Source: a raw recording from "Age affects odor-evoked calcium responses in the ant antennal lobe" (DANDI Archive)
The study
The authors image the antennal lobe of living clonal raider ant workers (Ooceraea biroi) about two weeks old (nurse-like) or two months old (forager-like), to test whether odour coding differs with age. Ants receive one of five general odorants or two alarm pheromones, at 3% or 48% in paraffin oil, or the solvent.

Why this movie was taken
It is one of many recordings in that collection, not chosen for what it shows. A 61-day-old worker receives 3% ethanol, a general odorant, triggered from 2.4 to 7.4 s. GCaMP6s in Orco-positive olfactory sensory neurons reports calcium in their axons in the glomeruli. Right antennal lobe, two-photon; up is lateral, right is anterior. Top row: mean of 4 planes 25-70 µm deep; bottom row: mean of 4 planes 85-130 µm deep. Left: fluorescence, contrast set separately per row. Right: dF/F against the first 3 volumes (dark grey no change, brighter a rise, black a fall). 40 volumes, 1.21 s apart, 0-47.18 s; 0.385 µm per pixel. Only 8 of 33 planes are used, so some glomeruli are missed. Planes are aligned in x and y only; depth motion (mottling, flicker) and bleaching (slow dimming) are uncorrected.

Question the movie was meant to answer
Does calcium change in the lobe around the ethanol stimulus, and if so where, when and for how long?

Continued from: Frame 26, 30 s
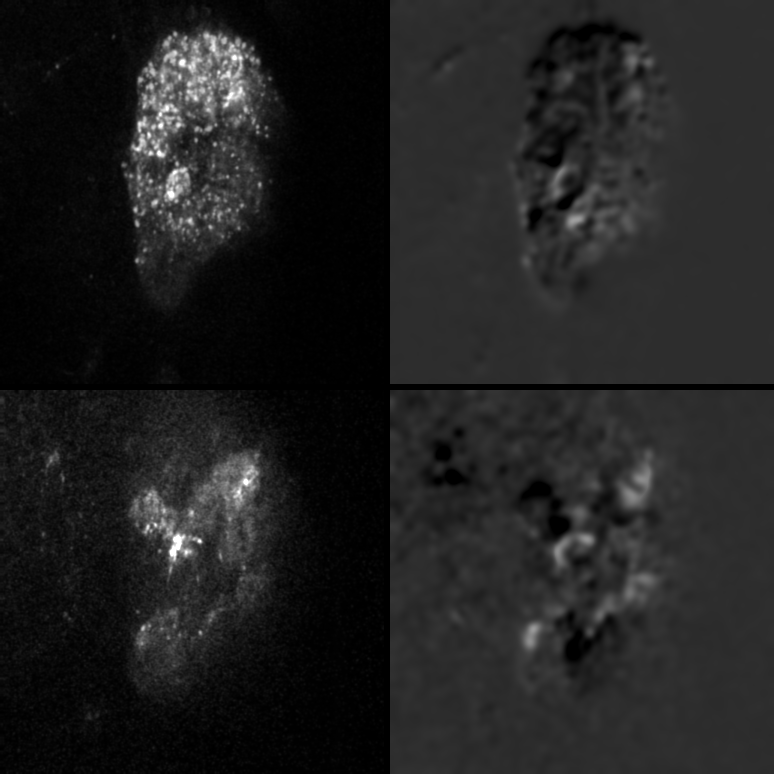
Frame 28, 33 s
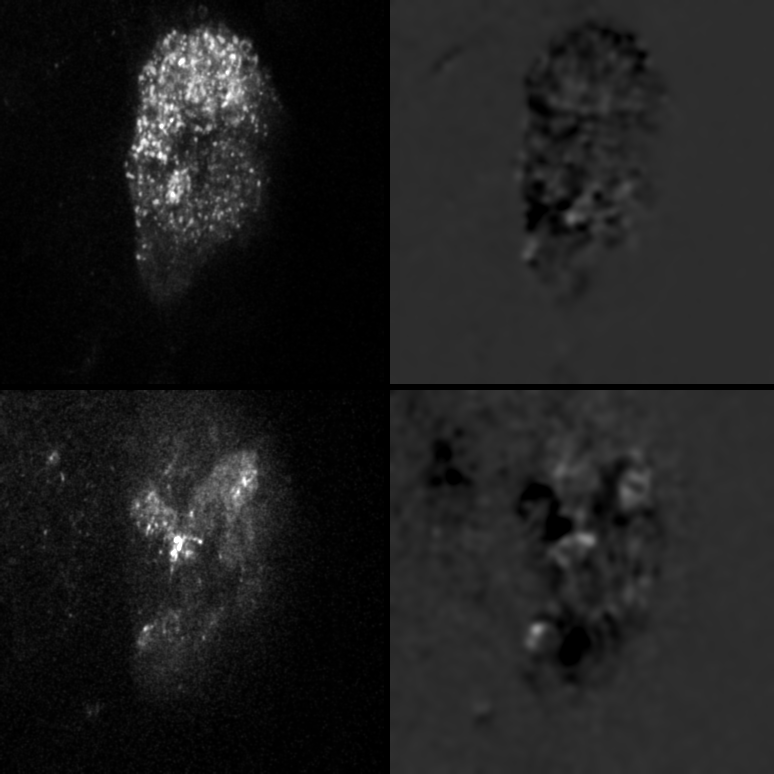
The sensory terminals still show no convincing ethanol response about 25 s after the trigger ended; the lobe holds fairly still to 31 s, then probably shifts back towards its 28 s depth. By 33 s the anterior-edge rise has nearly gone, a faint rise lateral to the posterior glomerulus has returned, and the arc beside the bright strand has closed into a wedge. These patches again switch together, as axons sharing one displacement should; independently firing glomeruli would have no reason to.

At the posterior edge of the medial neuropil, a compact rise weakens and becomes irregular at 31 s, then rounds up at 33 s. Spontaneous calcium entry into one glomerulus is possible, but the surrounding neuropil loses its outline and the adjacent fall becomes more compact, so movement is likelier.

In the shallow terminals, the curved medial rise holds at about half above baseline at 31 s, then drops to under 20% by 33 s. The anterior-lateral rise and dark lateral band give way to mottled falls at the same time, while the compact glomerulus loses its sharp outline, consistent with the same shift.

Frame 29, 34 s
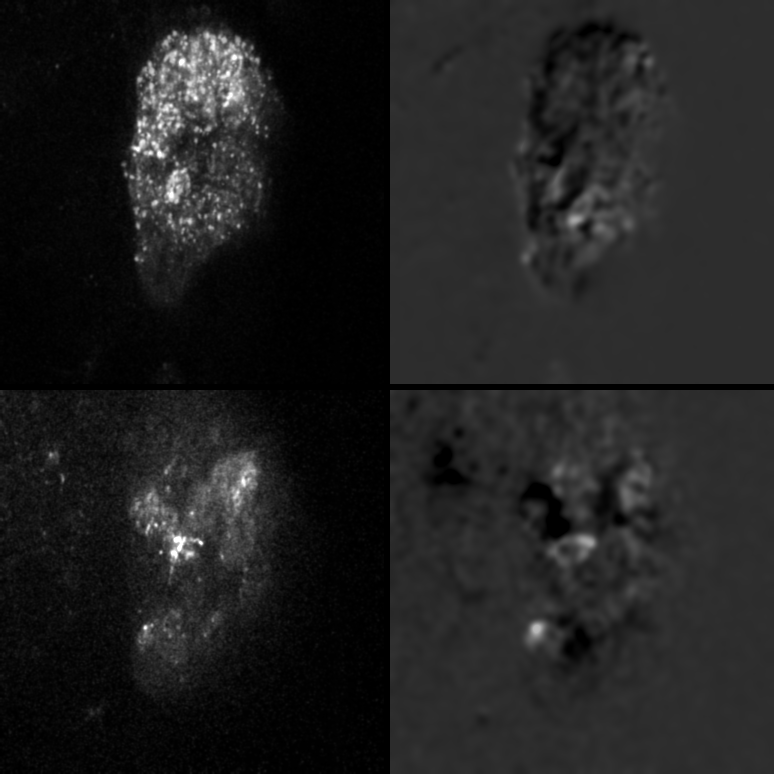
The sensory terminals still show no convincing ethanol response about 27 s after the trigger ended; the lobe has probably shifted again, partly back towards its 30 s depth. In the shallow terminals, the compact glomerulus regains a sharp outline with a narrow rise between elongated falls, while the lateral rim darkens as a band and the anterior-lateral border brightens, much as at 30 s. Just medial and anterior to that glomerulus, the curved rise returns within one volume to about half above baseline, as at 30-31 s and in the place of the 6 s candidate. Renewed calcium entry there is possible, but this rise keeps dropping and returning together with the lobe's edges, long after odour, which makes depth a better explanation.

The deep neuropil fits only a partial return. The wedge beside the bright strand opens into an arc, but the fall over the posterior glomerulus persists. At the posterior edge of the medial neuropil, the rise contracts to a brighter spot and the adjacent fall shrinks. Local firing cannot be excluded, although these simultaneous changes favour displaced axons.

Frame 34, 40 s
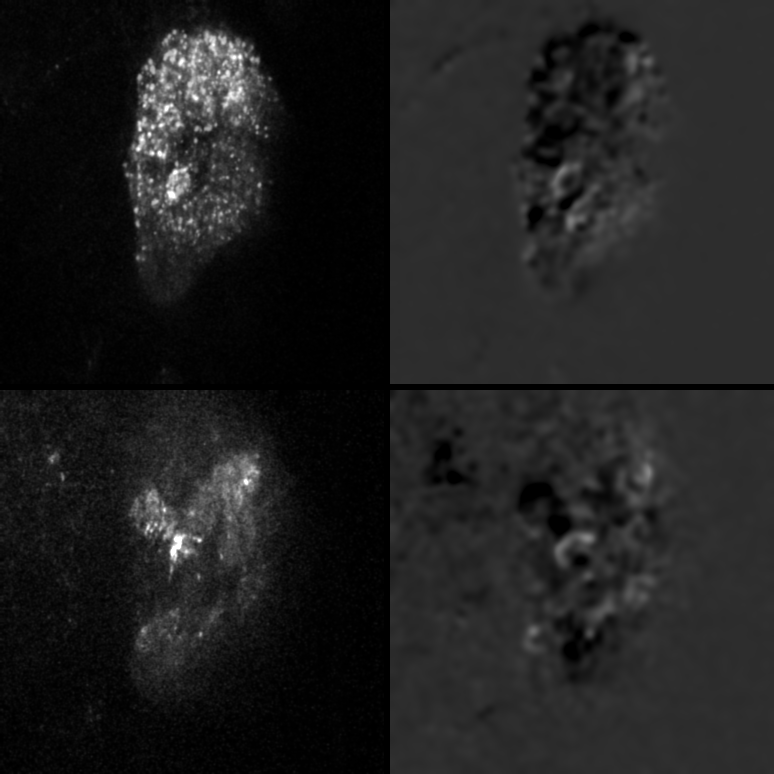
The sensory terminals still show no convincing ethanol response about 32 s after the trigger ended, and the bright medial spot now looks like displaced axons rather than firing ones. It vanished at 35 s, when the arc beside the bright strand also nearly disappeared. Both returned at 36 s, and by 40 s the spot was a small faint ring and the arc an open C. Calcium in GCaMP6s-filled terminals would probably leave a decaying trace, and independent glomeruli need not switch together.

The deep anterior-edge rise reappears at 40 s while much of the posterior glomerulus remains below baseline, so its earlier pairing with that glomerulus's recovery is not a fixed rule. Weak spontaneous firing there remains possible.

In the shallow terminals, the lateral and posterior falls deepen at 38 s, ease at 39 s and deepen again, too reversible for bleaching alone. The compact glomerulus gains a rise mainly along its rim, suggesting a shifted outline, and the earlier curved rise medial to it shrinks.

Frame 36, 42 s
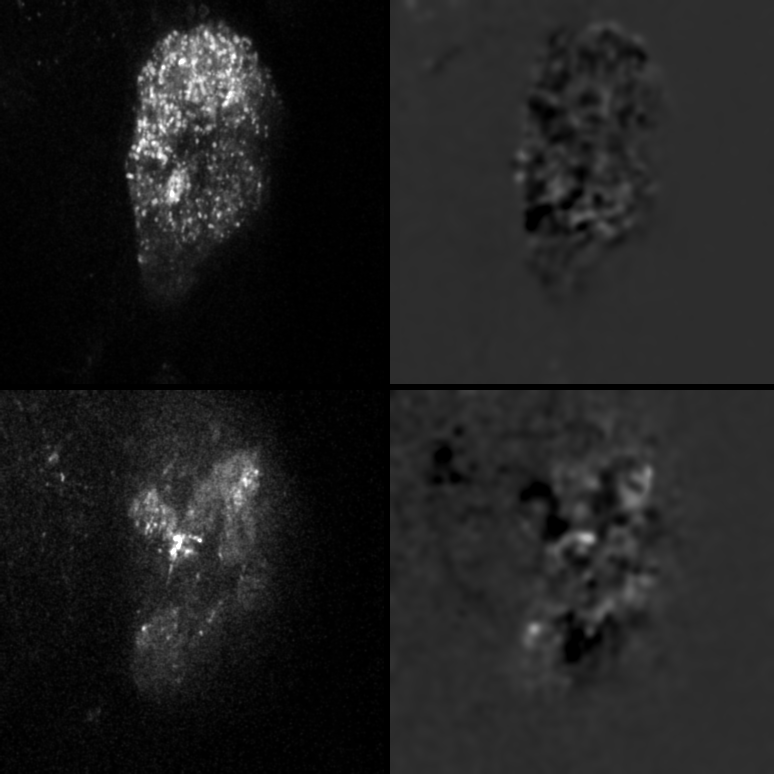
The sensory terminals still show no convincing ethanol response about 35 s after the trigger ended, and the lobe has probably shifted twice more. At 41 s the strong lateral falls in the shallow terminals ease, the anterior-lateral rise fades, the compact glomerulus loses its bright rim and the posterior border brightens. By 42 s the pattern breaks into finer rises and falls, and many puncta look drawn out along the lateral-medial axis, which suggests movement between planes within the volume. Bleaching cannot explain falls that reverse so quickly.

In the deep neuropil, the anterior-lateral and anterior-edge rises both become rings at 41 s. The anterior-edge rise loses its ring outline at 42 s without dimming, as the arc beside the bright strand shrinks to a short bar and the posterior glomerulus's fall narrows. The ring at the posterior edge of the medial neuropil becomes a compact spot again, without spreading to fill a glomerulus. Weak spontaneous firing remains possible, but such joint reshaping favours displaced axons.

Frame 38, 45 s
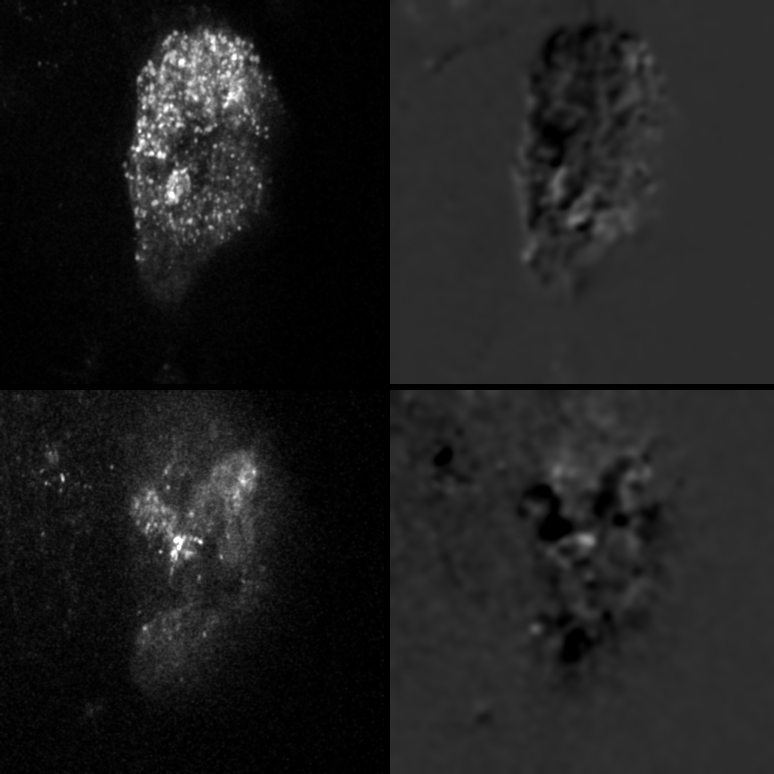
The sensory terminals still show no convincing ethanol response about 37 s after the trigger ended. The lobe stays fairly still to 44 s, then probably shifts abruptly. The deep anterior-lateral ring holds to 44 s, as active terminals might, but within one volume it shrinks to a faint remnant beside a spreading fall. The anterior-edge rise and the spot at the posterior edge of the medial neuropil weaken together with it, while the medial neuropil loses puncta and becomes a broader, smoother oval. Firing that stopped in all three places could dim them, but it would not redraw the neuropil.

The shallow terminals change in the same volume: the deep fall just medial to the compact glomerulus gives way to paired rises and falls, and the anterior border brightens. The curved rise at the 6 s candidate's place, never fully lost since 24 s, strengthens again to about 30% above baseline while the deep rises weaken. Its opposite swing, long after odour, further supports a depth effect there. Weak local calcium entry cannot be excluded.

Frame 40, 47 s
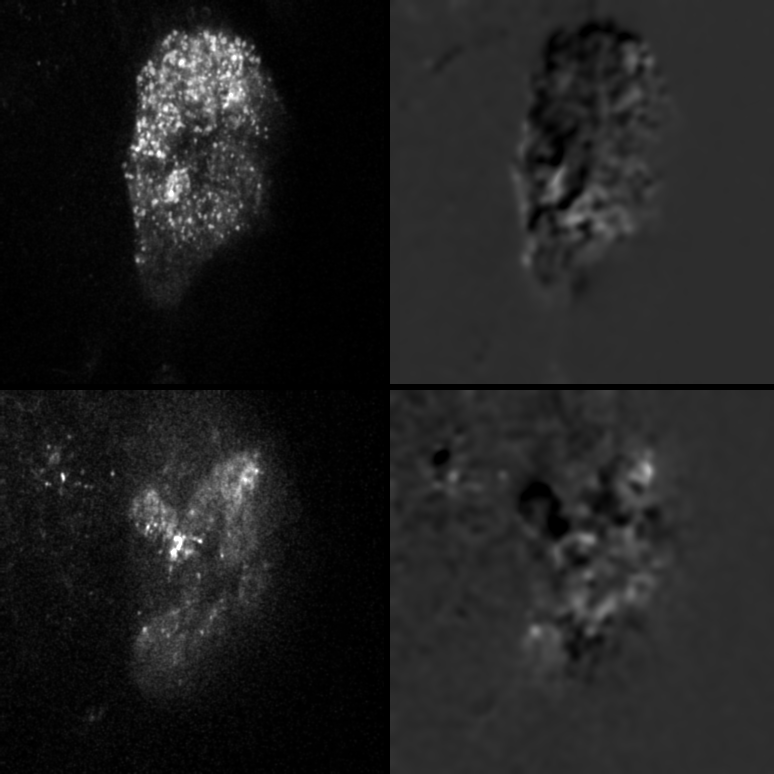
The sensory terminals end the recording, about 40 s after the trigger, with no convincing ethanol response; the shallow lobe has probably drifted back close to its 34 s depth. In the deep neuropil, the anterior-lateral remnant grows back into a ring by 46 s and brightens at 47 s to about a third above baseline, while the rise at the posterior edge of the medial neuropil spreads and the medial fall shrinks. Renewed firing could brighten these patches, but a row of axon puncta also appears along the medial neuropil, the posterior glomerulus regains its rounded outline, and the branched process outside the lobe gains puncta. The shallow compact glomerulus again shows a rise between elongated falls, and the curved medial rise climbs back to nearly 40%. The thin process outside the lobe has lost about three quarters of its starting signal, far more than the lobe has dimmed, so some displacement is lasting.

Across the movie, no glomerulus brightened in place after the trigger and decayed smoothly. Ethanol at 3% therefore evoked no calcium rise detectable above this motion. Weak responses, inhibition, or activity in unsampled glomeruli remain possible, and one trial cannot address ageing.

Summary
Olfactory sensory neurons carry odour signals from the antenna to glomeruli. Spikes there open calcium channels in the axon terminals, driving transmitter release and brightening GCaMP6s. Before the trigger (0-1 s), this lobe showed resting labelling: dense shallow puncta, one compact shallow glomerulus, and a deep posterior glomerulus beside a bright strand that is probably axons. Its pattern was already shifting. A shallow medial rise at 6 s, during odour, was the best response candidate, about a third above baseline. It faded through 10 s and was replaced by falls at 11 s. The same place was already raised at 0 s, rose weakly again at 15-19 s, and stayed raised from 24 s to the end, reaching about 50% at 30-31 and 34 s. From 8 s the deep posterior glomerulus stayed below baseline. A deep anterior-lateral rise began at 12-13 s and grew unevenly to about a third above baseline at 47 s, changing shape repeatedly. Elsewhere, arcs, rings and spots came and went, often together, while outlines and processes outside the lobe were redrawn. The tissue therefore probably moved repeatedly in depth, partly revisiting earlier positions, and this dominated the fluorescence changes.

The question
The movie answers this only partly. Fluorescence changed at many places, but no glomerulus brightened in place after ethanol onset and decayed smoothly, so I find no convincing odour-evoked calcium rise. The medial candidate lasted from about 6 to 10 s, but the same place was raised before odour and more strongly long after it, and I found no matching rise during odour in a second 3% ethanol recording of this ant. Late deep rises follow no timing expected from a 2.4-7.4 s stimulus. In another recording, this ant's 3% 3-hexanone response filled one deep anterior glomerulus from about 5 s, reached 70-80% and took over 10 s after the trigger to halve. A response like that in these planes would have stood out here. A much weaker rise could be hidden by depth motion, motion could also mimic inhibition, and unsampled glomeruli could have responded. This is failure to detect a response, not proof that none occurred, and says nothing about ageing.

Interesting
1. The deep posterior glomerulus shows a fall by 8 s that remains, about 14%, at 47 s, although its outline partly recovers. Structures outside the lobe lose more: the thin shallow process about three quarters of its signal, the deep branched one about a third. Lasting displacement, perhaps with bleaching, is likeliest; suppressed resting firing in the glomerulus is possible (low confidence). Solvent trials with a calcium-insensitive red marker and full-depth registration would separate these.

2. The tissue was already shifting between the first volumes, before the trigger, and the largest shallow jumps came at 24-25, 33 and 41 s. The motion is therefore not clearly tied to odour; muscle activity or haemolymph pumping may drive it. Filming the body during blank, solvent and ethanol trials would test this.

3. The compact shallow glomerulus stays brighter than its surroundings throughout, despite changing edges, and is equally conspicuous in two other recordings of this ant. It could contain more axons, more GCaMP6s or higher resting calcium. The brightness is clear, its cause is not. Anti-GFP staining, axon counts and calcium-independent fluorescence would separate labelling from activity; imaging after silencing antennal input would test resting firing.

